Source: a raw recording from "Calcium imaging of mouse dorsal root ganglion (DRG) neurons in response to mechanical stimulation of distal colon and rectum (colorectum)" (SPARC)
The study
The authors remove mouse colorectum with its spinal nerves and T12 to S1 DRGs still attached, keep them alive in warm Krebs solution, stimulate the colorectum mechanically and chemically, and record which ganglion neurons respond and where they lie.

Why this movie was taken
It is one of many recordings made to survey colorectal sensory neurons across ganglia; nobody chose it for what it shows. S1 ganglion, female, 19.5 weeks, zymosan group. VGLUT2 sensory neurons express GCaMP6f (brighter when calcium rises); widefield. The stimulus, read from the file name, is probably graded distension (15 to 60 mmHg); onset times are not recorded. Only a small share of a ganglion's neurons serve the colon. Top: fluorescence as deposited, reduced in size. Bottom: same field, aligned, each spot's rise over baseline relative to its surroundings (black none, white 4%), lightly smoothed; it hides field-wide changes, and focus shifts, movement or drifting debris can light it up. Rings or crescents during shifts are probably dust. 175 frames, one in 12 kept, over about 35 s (timed from this mouse's other recordings), so brief events can be missed. Scale unknown.

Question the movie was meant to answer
Do any neurons in this ganglion change calcium during the recording, and if so which, when and how?

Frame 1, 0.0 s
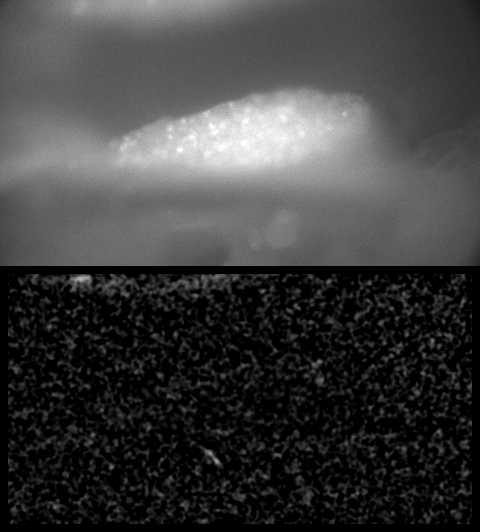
The S1 dorsal root ganglion holds the cell bodies of sensory neurons, each sending one axon branch to the periphery and another toward the spinal cord. A minority serve the colorectum, whose wall stretch opens mechanically gated channels in their endings. Spikes then travel up the nerve and can invade the soma, where voltage-gated calcium channels open. GCaMP6f reports that calcium, rising quickly and decaying over some hundreds of milliseconds or longer, so a spike train should appear as a cell-sized brightening. Distension will probably test which neurons respond; in other work, zymosan in the colon sensitises such afferents, though one ganglion cannot show that.

At the start, the ganglion is a tapered body packed with rounded somata, some much brighter than their neighbours. That steady brightness probably reflects differences in GCaMP level, resting calcium and depth, and does not by itself mean firing. The rise map shows no convincing active neuron: a faint pair of spots within the ganglion, toward its blunt end, barely exceeds the noise and needs following. The clearest signals, a short streak beside the ganglion and a patch in the blurred tissue across the bath, lie outside it and probably reflect movement or debris. The neurons look mostly quiet, although a calcium rise shared by the whole ganglion could be hidden.

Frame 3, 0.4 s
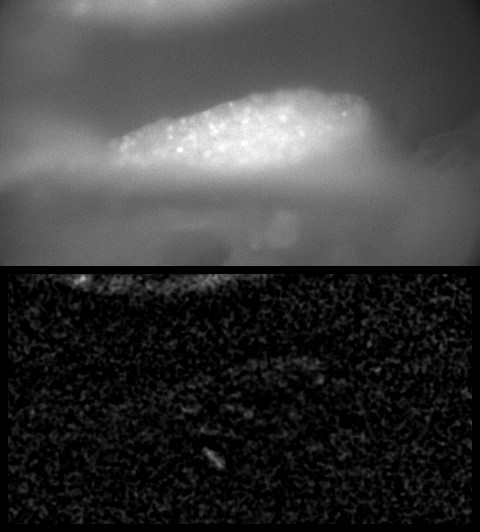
No neuron has yet produced a clear calcium transient; the ganglion instead fades slightly as a whole. Its mean fluorescence falls by about half a percent in these 0.4 s, and the bath dims with it, so fading of the indicator or lamp explains this better than calcium leaving every neuron at once.

In the rise map, a faint, diffuse band develops along the ganglion's upper margin toward the blunt end, with weaker patches deeper among the somata. A spike train in one colonic afferent should load its own soma and leave its neighbours dark. In the raw fluorescence this margin does not rise above the rest of the ganglion, and the somata have not moved, so the band is more probably uneven fading than calcium entry, although low-level entry in several neurons cannot be excluded.

Of the earlier pair of spots, the upper one now blends into this band. The lower persists, so it is less likely to be random noise, but it does not grow. The streak beside the ganglion also persists and still lies outside the neurons.

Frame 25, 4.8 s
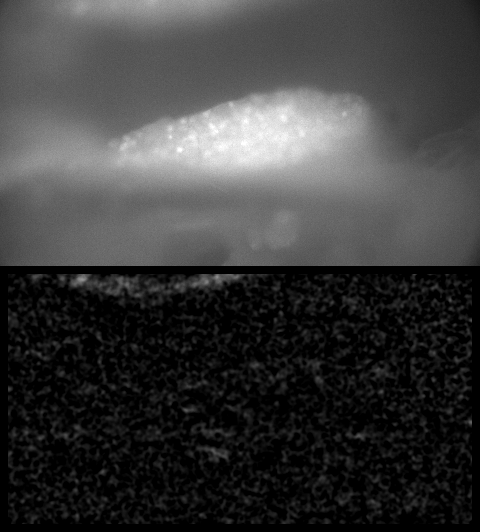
The S1 neurons remain quiet at the sensitivity of this recording: over more than four seconds, no soma brightens and decays as a spike train's calcium load should. The diffuse band along the upper margin fades into the noise after about 2 s without resolving into individual cells. The somata keep their sharpness and position, so focus loss is not hiding transients here; the whole ganglion dims by a further half percent or so, mostly in the first second, as fading indicator would.

The lower spot of the early pair weakens overall, so it is probably not a firing neuron. The streak beside the ganglion changes its tilt and at 4.0 s disappears from the bath, while a dark streak of the same length and slant lies over the nearby somata; it is back outside, faintly, by 4.8 s. It is therefore probably an elongated particle floating in front of the tissue, bright against the dim surroundings and shading the cells when it crosses them. If distension has begun, it has not visibly recruited any neuron; without an onset time, this could equally be the unstimulated state.

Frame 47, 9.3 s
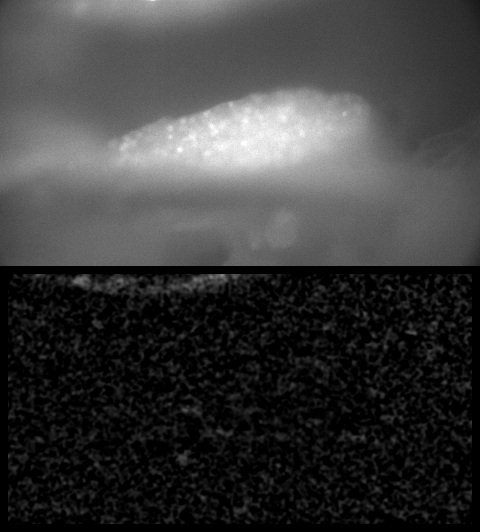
The S1 neurons stay quiet: over these four and a half seconds no soma shows the rise and decay that GCaMP6f would report for a strong spike train. Two faint crescents hover near the noise over the middle of the ganglion; the one nearer the tapered end is still there at 9.3 s. Each has a faint dark arc opposite it, about three soma widths away. A firing neuron should fill its own soma with calcium, so these paired edges are more probably the rims of dust shadows than calcium entry. The bright somata keep their pattern, which fits differences in GCaMP level or resting calcium.

From about 6.5 s the particle beside the ganglion travels toward the tapered end while turning through several tilts, and it is faint by 9.3 s, as tumbling in the bath would make it. Colonic afferents in this ganglion may be few: in other work on mice, only 8% of recorded lumbosacral colorectal afferents lay in S1 [PMC6513768]. They may also be out of focus or not yet stimulated, so the silence does not show that they are unresponsive.

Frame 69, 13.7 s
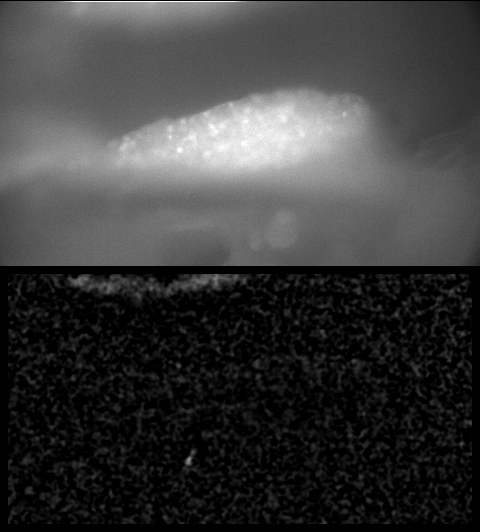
The S1 neurons still show no calcium transient, now almost 14 s into the recording. The faint patch among the somata toward the tapered end, which lingers until about 10.7 s, is the last of the two crescents and fades without ever filling a cell body.

It fades as the ganglion itself slips slightly toward the tissue across the bath. From 10.7 to 11.5 s the ganglion sits displaced by less than a tenth of a soma's width, with a thin bright rim along its upper margin, and at 11.7 s the realigned recording brings it back. A rim along one whole margin, with no single soma brightening, fits movement rather than calcium entry.

The strongest compact signal lies just outside the packed somata. It brightens unevenly from about 10 s and persists to 13.7 s, rotating between slanted and nearly upright while it swings back and forth over about three soma widths. An active axon would brighten along a fixed path, so this is probably the same particle, now rocking as if caught on tissue. The tissue edge across the bath stays raised over a broad strip.

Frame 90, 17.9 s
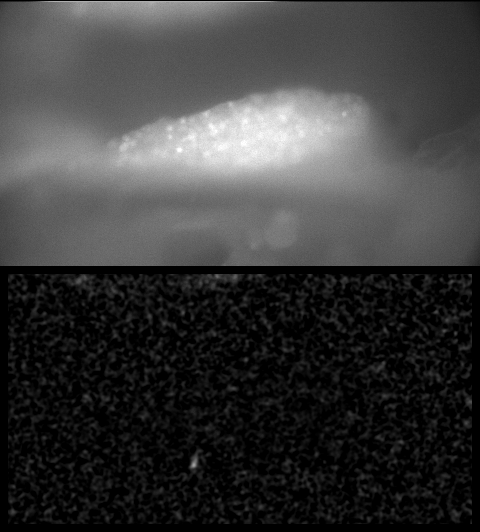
The S1 neurons remain quiet: from 13.7 to 17.9 s, no soma in the rise map fills and then fades as it would after a strong spike train. The bright cells keep their pattern in the raw image, so their brightness still looks like a standing difference between neurons.

The ganglion's position in the frames is what changes. It sits displaced by less than a tenth of a soma's width from 15.7 to about 17.3 s, and from 16.3 s its mean fluorescence drops by half a percent while the surrounding bath gains about as much and the bright somata soften slightly. Light moving from the cells into their surroundings fits a small focus change; calcium leaving every neuron would not brighten the bath. The tissue edge across the bath strengthens over the same period, and both return together between 17.3 and 17.9 s. The shared timing shows that the edge signal follows displacement of the preparation, with no cells behind it. A change in distension pressure might tug on the tissue, but nothing here shows that, and no recruited neuron is detectable.

The particle beside the somata keeps fading and returning at changing tilts almost in place, still as if caught.

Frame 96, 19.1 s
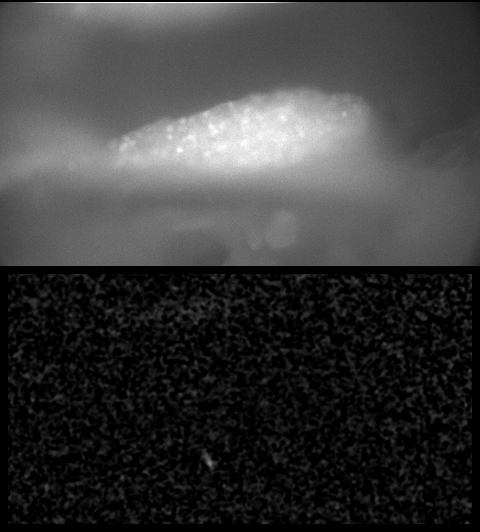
The S1 neurons remain quiet: no soma rises above the noise and then decays between 17.9 and 19.1 s. A weak patch at the outer rim of the blunt end is present at 17.9 and 18.1 s but lost by 18.5 s. It lies at the ganglion's edge and never fills a rounded cell body, so a slight shift explains it better than calcium entry.

The strip of tissue across the bath loses most of its remaining raised signal by about 18.7 s, just as the ganglion is realigned by a further step. A faint haze then appears in the cell-free gap, but the gap's own fluorescence does not rise, so the haze is only a contrast against the dimmer strip. Tissue and ganglion keep their spacing, so the preparation is probably moving as one piece.

The particle beside the somata reverses its tilt and hops toward the blunt end between 18.3 and 18.5 s, then holds nearly still. An axon could not relocate like this, and my "caught" reading needs loosening: it is at most weakly tethered.

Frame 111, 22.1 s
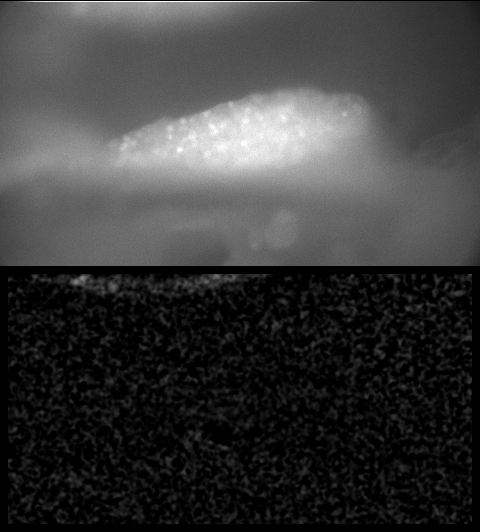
The S1 neurons stay quiet for most of 19.1 to 22.1 s, but one weak candidate begins at the end: a compact spot among the central somata stands about 1% above its surroundings from about 21.7 s. It is roughly soma-sized and stays in place, as calcium entering one neuron would, but it is near the noise and needs following.

The particle swings toward the somata, changes tilt and is brightest at about 20.9 to 21.1 s. By 22.1 s it has nearly vanished from the bath, and a dark patch of similar length has appeared over the lower somata beside it. A floating particle that looks bright against dim surroundings and shades bright cells would make that exchange, as at 4.0 s; a fixed axon would not.

At 22.1 s the haze in the cell-free gap goes and the tissue edge across the bath looks raised again. The ganglion steps back in the field at the same moment, while its distance from that tissue hardly changes, so this is movement of the whole preparation. Soma sharpness does not change measurably. The cause of the movement is not shown.

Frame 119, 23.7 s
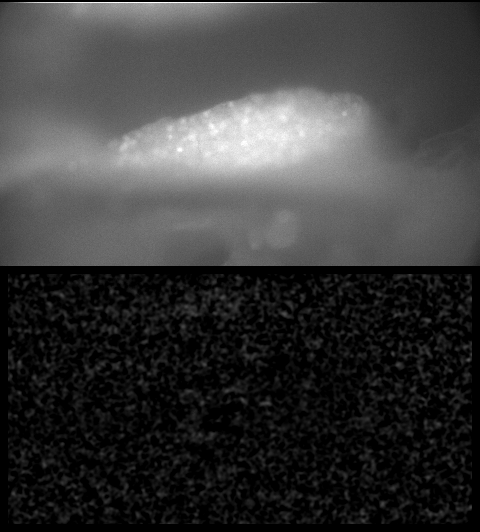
One spot among the central somata now gives the best candidate for a calcium response so far. Already about 1% above its surroundings at 22.1 s, it peaks near 1.7% at 23.3 s and is still about 1.4% at 23.7 s. It is round, slightly smaller than a soma, fixed in place and alone, as one afferent loading with calcium would be. When the ganglion occupied nearly the same position, from 12 to 15 s, the spot was absent, so position alone does not explain it. Even so, it is weak, and it lies on the rim of one of the faint dust shadows, so I would call it possible rather than shown.

A darker patch lies over the lower central somata, close to where the particle left the bath, and gains faint rims by 23.7 s. GCaMP6f could dim if resting calcium fell, but a moving patch the length of the particle is better explained by the particle shading the cells.

The tissue across the bath keeps its raised edge until about 23.5 s and loses it by 23.7 s, when the ganglion steps in the field again. If the gut wall is being stretched, at most one cell here hints at a response.

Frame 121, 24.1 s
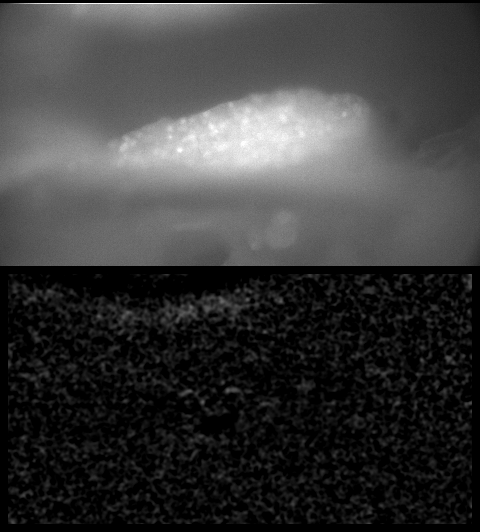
The possible response among the central somata fades while the preparation moves. The compact spot falls from about 1.4% above its surroundings at 23.7 s to 0.8% at 24.1 s. A fall over a few tenths of a second is within GCaMP6f's range, but it coincides with a shift of the ganglion between 23.7 and 24.1 s, so movement may have helped to hide it.

In that same shift, two short crescents sharpen among the upper somata, each with a dark arc about three soma widths away. A firing neuron would fill with calcium signal, or form a ring of its own size if GCaMP6f is excluded from its nucleus. These arcs outline discs wider than a soma, at the places where fainter arcs lay in the first ten seconds, with bright and dark rims now exchanged. That is what a fixed dust shadow does when the ganglion slides beneath it.

The tissue across the bath dips below baseline at its edge and haze appears in the neighbouring gap, but the gap does not brighten in itself. The ganglion moves in the field toward that tissue, and the tissue moves with it. What pulled on the preparation is not shown. The dark patch over the central somata persists.

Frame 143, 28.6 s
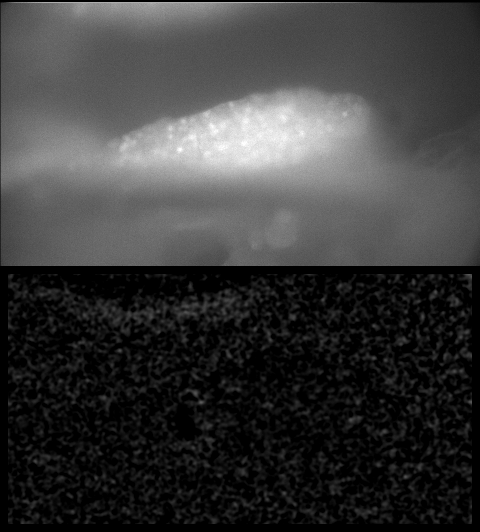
The S1 neurons give no further candidate response from 24.1 to 28.6 s; the spot among the central somata is back at baseline by about 24.7 s. A small, faint spot near the lower margin of the blunt end recurs, most clearly around 27.2 s, and is still just detectable at 28.6 s. It flattens into a short arc by about 28.4 s and shows no rise and decay of its own, so it is more probably the rim of another dust shadow than a weak response in one cell.

The dark patch among the central somata moves toward the tapered end and turns from lengthwise to upright by 27.8 s. Neurons losing calcium would stay in place, so this is the drifting particle shading the cells beneath it. The nearby crescents fluctuate and largely fade by 28.6 s, without filling into somata.

The ganglion holds most of its shifted position, with small excursions, until it begins to step back at 28.6 s. The crescents weaken in that same step, which fits shadows fixed outside the tissue. No recruited afferent can be identified in this interval.

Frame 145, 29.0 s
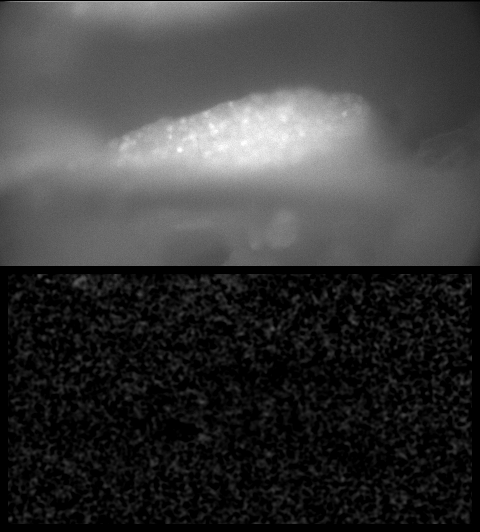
The S1 neurons show no calcium transient from 28.6 to 29.0 s, while the ganglion finishes stepping back in the field. The haze in the cell-free gap and the below-baseline strip at the tissue edge mostly disappear together by 28.8 s, and a faint rise returns to the edge by 29.0 s. The spacing between ganglion and tissue hardly changes, so the preparation has probably moved back as one piece, reversing the shift near 24 s.

The faint spot near the lower margin of the blunt end is lost by 28.8 s, in the same step. GCaMP6f could fade that fast, but the timing favours a dust-shadow rim over an afferent that stopped firing. The spot that brightened among the central somata near 23.3 s does not reappear, although the ganglion is close to the position it held then.

The dark patch among the central somata turns from upright to lengthwise within 0.4 s and slides toward the lower margin. Neurons cannot rotate like this in place, which strengthens the shading-particle reading. The crescents beside it weaken further without filling any soma.

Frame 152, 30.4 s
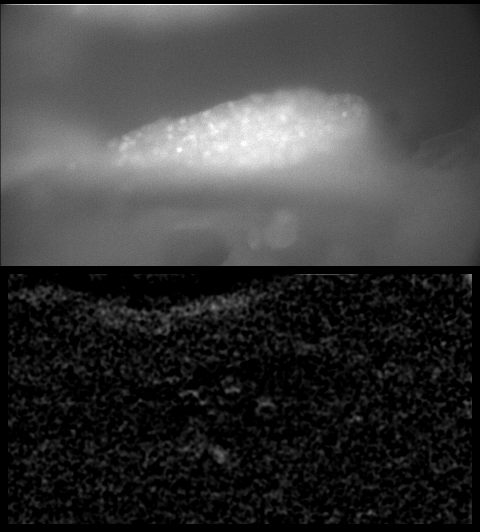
The S1 neurons show no convincing calcium transient, but the preparation makes its largest shift so far just before 30.4 s. Between 30.2 and 30.4 s the ganglion moves in the field toward the tissue across the bath by roughly half a soma's width, and the tissue moves nearly as far. In the rise map a band appears in the cell-free gap beside a strip of tissue below baseline, but the gap itself does not brighten, so the two have not closed together.

Arcs and a partial ring appear together among the central somata in the same step. A soma with a GCaMP6f-free nucleus could look ring-like, but these outlines are wider than a soma and lie where arcs appeared in the earlier shift, so they are probably the rims of fixed dust shadows.

The dark patch fades at the ganglion's lower margin by about 29.4 s. A slanted bright streak takes over just below the somata at 29.8 to 30.0 s and is replaced by a patch farther toward the blunt end at 30.4 s. This is probably the particle leaving the bright ganglion, dark over the cells and bright beyond them. What pulled the preparation is not visible, and distension remains only a guess.

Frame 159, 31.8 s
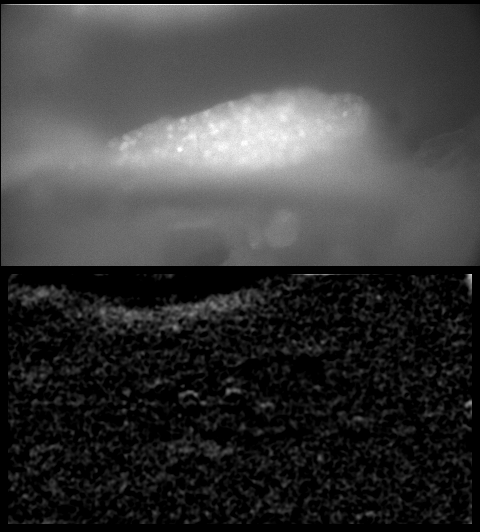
The S1 neurons still show no calcium transient; the preparation instead holds its shifted position from 30.4 to 31.8 s and deforms slightly. The tissue beyond the blunt end slides a little relative to the tapered end. Several somata along the upper margin lose contrast by about 5 to 7%, while those at the tapered end sharpen by a few percent, so the ganglion has probably tilted in focus. That could hide weak responses near the upper margin, but not across the whole ganglion.

Two arcs among the central somata sharpen and stay put for over a second without filling into cells, while the partial ring nearby weakens. Sustained firing could hold GCaMP6f signal up this long, but each arc has a dark partner about three soma widths away, and they last as long as the displacement, as rims of fixed dust shadows would. The faint spot near the lower margin of the blunt end returns at 30.6 to 31.0 s with the shift, again without identifying an afferent.

The patch below the somata flattens from steep to shallow and nearly fades, as a turning particle would.

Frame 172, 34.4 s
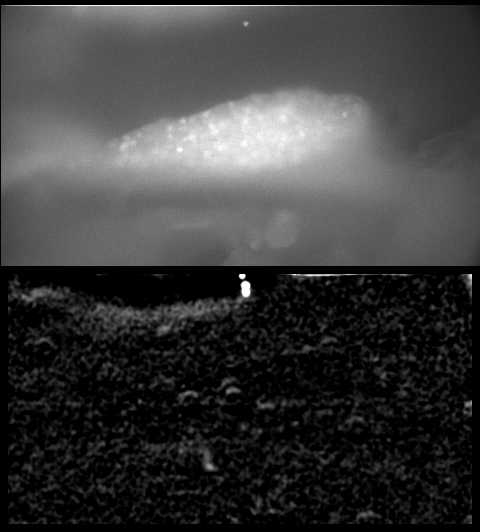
The S1 neurons stay silent from 31.8 to 34.4 s: no soma fills with calcium signal and decays. The arcs among the central somata persist, and similar faint arcs now lie outside the ganglion, where no neurons are in focus, which strengthens the reading that dust shadows stay fixed while the tissue shifts. The recurring spot near the lower margin of the blunt end has opened into an arc, part of a third such ring, and not a weakly active afferent.

The strongest rise of the movie belongs to a compact particle in the cell-free bath. In the raw image it first appears at 34.2 s and moves toward the ganglion by 34.4 s, as no neuron could; its mark in the rise map at 34.0 s comes from smoothing in time. The particle below the somata keeps tilting. The ganglion moves slightly farther at about 32.8 s and then remains displaced.

No responding neuron can be identified in this interval. Colonic afferents here may be absent, out of focus, unstimulated or too briefly active for this sampling, so the silence says nothing firm about zymosan or distension.

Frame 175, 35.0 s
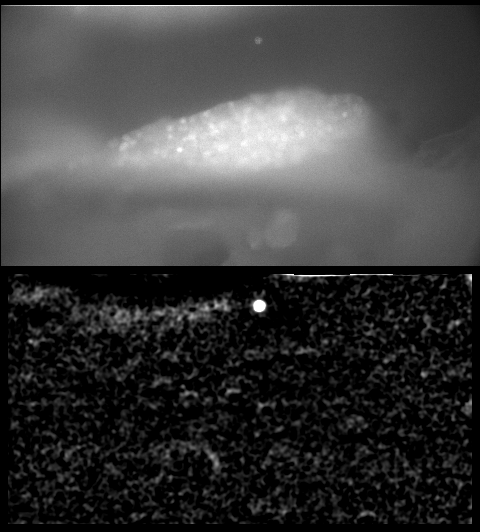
The S1 neurons stay silent through the last 0.6 s: no soma fills with calcium signal, and the bright cells keep their standing pattern to 35.0 s.

The two main arcs among the central somata hold their places and weaken only slightly by 35.0 s, when the map's noise is also coarser, so this is no calcium decay. The preparation stays displaced in the field, and the dust-shadow rims persist with it.

The bath particle keeps moving toward the ganglion and its blunt end, growing wider and dimmer as it probably leaves focus. It is a single particle in the raw image, so its double spot in the rise map at 34.4 s is probably smoothing between frames. The particle below the somata leans further. Without a known stimulus onset, the lack of detected responses cannot distinguish unresponsive afferents from unstimulated ones.

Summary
Somata in the S1 ganglion belong to sensory neurons, a minority of which serve the colorectum. Stretch of the gut wall opens mechanically gated channels in their endings; spikes travel up the nerve and can invade the soma, where calcium enters and GCaMP6f brightens. Over 35 s no soma did this clearly. One spot among the central somata brightened weakly from about 21.7 s, peaked near 23.3 s at about 1.7% above its surroundings and was gone by 24.7 s. Bright and dim neurons otherwise kept their pattern, so the differences probably reflect GCaMP level, resting calcium and depth. The ganglion's mean fluorescence fell by about 2.4%, without a shared rise that looked like calcium.

Most other change was mechanical. The ganglion moved in the field with the tissue across the bath: slightly near 10.7 s, further from 17.5 to 18.7 s, back at 22.1 s, forward at 23.7 to 24.1 s, back at 28.8 s, and by about half a soma's width just before 30.4 s, staying displaced to the end. Crescents in the rise map are rims of fixed dust shadows that the tissue slid beneath. An elongated particle tumbled beside and in front of the somata, and another entered the bath at about 34.2 s.

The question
Partly answered: no neuron gave a convincing response, and one gave a weak candidate, at 21.7 to 24.5 s. It was compact, fixed and alone, and it was absent when the ganglion held nearly the same position at 12 to 15 s and 28.8 to 30.2 s. Against it, it lies on the rim of a dust shadow, faded during a shift and was little stronger than the largest artefacts. Before 30 s, a soma-sized rise of about 3% lasting a second would have stood out. Another recording of this ganglion, in a different focal layer (20200608_S1_Lyr2_2d), shows what a probable response looks like: one soma-sized spot rises about 6% near 26 s, decays over about 2 s and rises again near 33 s. Nothing that strong occurs here. The weak spots near the blunt end at 0.0 and 27.2 s do not count: the first only faded, and the second was a dust rim. Brief, weak or out-of-focus responses could be missed, and without a stimulus time the silence does not show unresponsive afferents or any zymosan effect. Few responders are expected: in other work, 8% of recorded lumbosacral colorectal afferents lay in S1 [PMC6513768].

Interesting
1. The candidate spot lies within about one soma's width of the strong responder in the other layer. It could be that cell seen out of focus, a neighbour, or chance. My confidence is low. Full-rate traces at this site in both layers, with pressure recorded, would tell.

2. The whole preparation shifts both ways along one axis, and after 30.4 s the ganglion tilts slightly: upper somata soften while the tapered end sharpens. Gut contractions or pressure steps might pull through the attached nerves; perfusion or handling could too. I am fairly sure of the movement, but its cause is a guess. Recording pressure and gut video together, then relaxing the muscle with nifedipine, would separate these.

3. No ongoing activity is apparent, although inflamed tissue can drive spontaneous firing in DRG neurons in other work [PMC11017743]. The neurons may be truly quiet, or this sampling may miss sparse spikes. My confidence is low. Full-rate analysis, nerve stimulation or potassium as a positive control, and many zymosan and control ganglia would test this.

